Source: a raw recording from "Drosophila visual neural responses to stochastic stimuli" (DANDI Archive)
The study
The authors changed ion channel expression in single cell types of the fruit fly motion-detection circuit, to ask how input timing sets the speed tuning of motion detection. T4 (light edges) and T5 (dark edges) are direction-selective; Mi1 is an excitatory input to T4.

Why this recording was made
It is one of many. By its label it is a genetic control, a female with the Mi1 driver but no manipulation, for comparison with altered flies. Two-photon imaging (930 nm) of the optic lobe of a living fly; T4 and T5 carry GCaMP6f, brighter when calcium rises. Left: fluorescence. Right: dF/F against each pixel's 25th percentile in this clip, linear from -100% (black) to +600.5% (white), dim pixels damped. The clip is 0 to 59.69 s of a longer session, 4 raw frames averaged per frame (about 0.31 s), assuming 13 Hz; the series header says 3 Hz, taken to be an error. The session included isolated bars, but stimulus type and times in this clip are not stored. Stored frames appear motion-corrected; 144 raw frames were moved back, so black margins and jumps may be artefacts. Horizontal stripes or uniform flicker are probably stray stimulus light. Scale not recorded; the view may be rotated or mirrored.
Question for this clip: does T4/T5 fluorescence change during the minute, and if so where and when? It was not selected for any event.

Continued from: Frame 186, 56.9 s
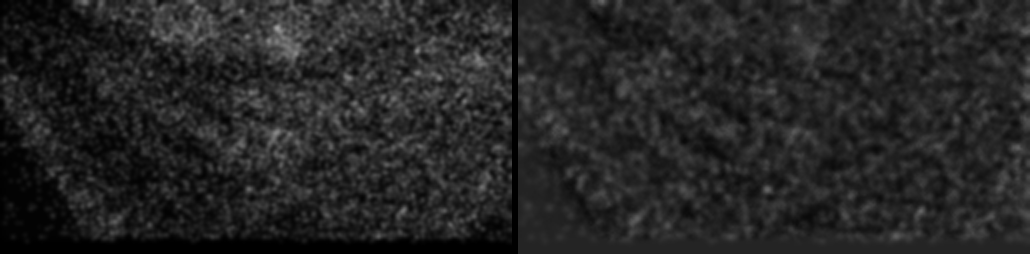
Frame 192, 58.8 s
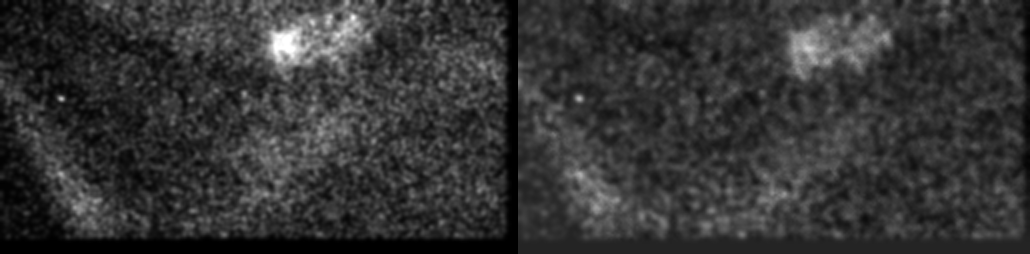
A compact group of T4/T5 terminals becomes strongly active again, ending the pause. The layer patch faintly seen at 56.9 s is modestly raised by 57.2 s, stronger at 57.5 s and very bright by 57.8 s in both signals. The layer was already in view, so calcium entry explains this better than a focus change. At 57.8 s a beaded oblique strip, probably a row of varicosities, is also bright across a narrow gap. Core and strip fall on the same tissue as the pair at 9.2 s, so the same terminals are probably responding again.

The strip looks diffuse at 58.2 s but crisp at 58.5 s, with the core still very bright, so the merged signal at 58.8 s is probably mostly blur, although the core may have begun to fall.

Raised calcium travels along the margin. The end nearest the curved bands brightens from 57.2 s, the middle follows by 58.2 s, and by 58.8 s the strongest part lies nearer the far end as the first end fades. Successive visual locations being crossed by an edge would do this. A facing arc, partly resolved into a thin process at 58.5 s, also rises modestly. The uniform haze starts rising again, so the display was probably brightening.

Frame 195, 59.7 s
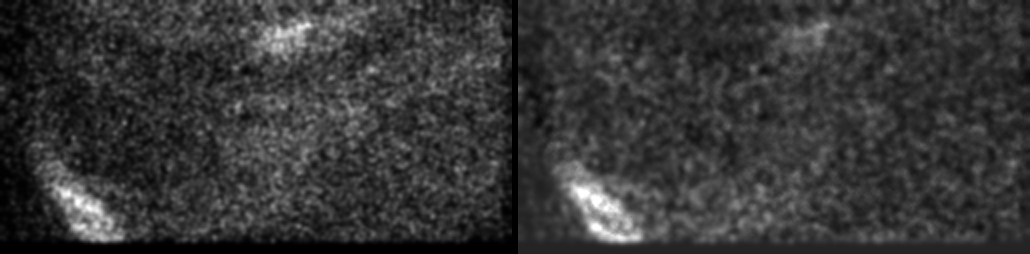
The first T4/T5 group loses its calcium while activity arrives at the far end of the oblique margin. At 59.1 s the core and the neighbouring strip are separate and bright again, so the merging at 58.8 s was mostly blur. The core then weakens, and by 59.7 s its rise is under half its peak, which fits input ending and calcium being removed.

The margin's far end rises stepwise: one bright focus at 59.4 s, then several along the segment by 59.7 s, in both signals. The field shifts, but this segment was already in view, so calcium entry is likely, although better focus could add to it. The end nearest the curved bands is back at rest, so activity has crossed the margin in a little over 2 s.

The same order, core and strip, then the near end of the margin, then its far end, occurred between 8.3 and 11.4 s, about 49 s earlier and in the same tissue, also as the uniform haze was rising. A repeated stimulus crossing the same visual locations is therefore likely, though its type is unknown. The clip ends before the far end's decline, so that response's duration cannot be judged.

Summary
T4 and T5 compare visual inputs that arrive with different delays, so an edge moving in the preferred direction raises calcium in retinotopically matched axon terminals. T4/T5 processes here rested near baseline between local responses. A facing pair responded from 0.6 to about 3 s. From 8.3 s a mid-neuropil core and strip became strongly active, activity passed along the oblique margin (9.2 to 11.4 s) and a strip facing it (11.4 to 12.6 s), and a distant patch (12.0 s), a broad band (14.2 s) and a field-edge site (14.5 s) followed. From 23.4 to 26.8 s a paired response travelled along facing layers, then along one curved band. Another strong series ran from 33.2 to 36.9 s. Weak pairs appeared at 37.5 to 39.4 and 47.1 to 49.2 s. The core, strip and margin lit again from 57.2 s. A uniform haze, equal in bright and dim tissue, rose from about 9, 32.6 and 57 s and fell from about 21.5 and 44.5 s. It is probably stray display light, and most responses fell within its rises and falls.

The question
Yes, T4/T5 fluorescence changes, and the movie answers where and when clearly. Local sites rose above the haze at 0.6 to 3.1, 8.3 to 15.7, 23.4 to 26.8, 33.2 to 36.9 and 57.2 to 59.7 s, and weakly at 28.0 to 29.2, 37.5 to 39.4 and 47.1 to 49.2 s. Most of 16 to 23, 30 to 32.5, 40 to 46 and 53 to 56.5 s was quiet. The field-wide change is not calcium, because it is additive and uniform. The haze makes a visual cause likely, but stimulus type and direction, T4 versus T5, layer identity and speed tuning cannot be determined, and one control fly cannot show what altering Mi1 does.

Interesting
1. The haze repeats about every 24 s, and its timing is nearly the same in another Mi1-driver control and a CT1-driver control, whose main responses also fall near its rises and falls. A shared visual stimulus therefore probably drives the bouts. The strongest responses come as light rises, which suits T4, and weaker ones as it falls, which suits T5. The same terminals respond about 49 s apart, with a different pattern between, so edge direction may alternate. Confidence is fairly high for a stimulus, low for T4 versus T5. Align the whole session with stimulus logs.

2. Raised calcium travels. It crosses the margin in a little over 2 s near 9 and 57 s, with the same order partly seen near 34 s, the facing strip in about 1.2 s, and the curved band between 23.4 and 26.5 s. A moving edge crossing retinotopic columns is likely; separate processes lit in turn are possible. Confidence is moderate. Vary edge speed: crossing time should scale with it.

3. Facing layers were active together at 0.9, 23.4, 33.8, 38 and 48 s, as if holding one visual location with different preferred directions. But the patch that faced active mid-neuropil tissue at 33.8 s lit about 3 s after the core in the first long bout, so pairing is not fixed. Confidence is moderate. Map receptive fields and direction preferences with local bars, using a layer marker.

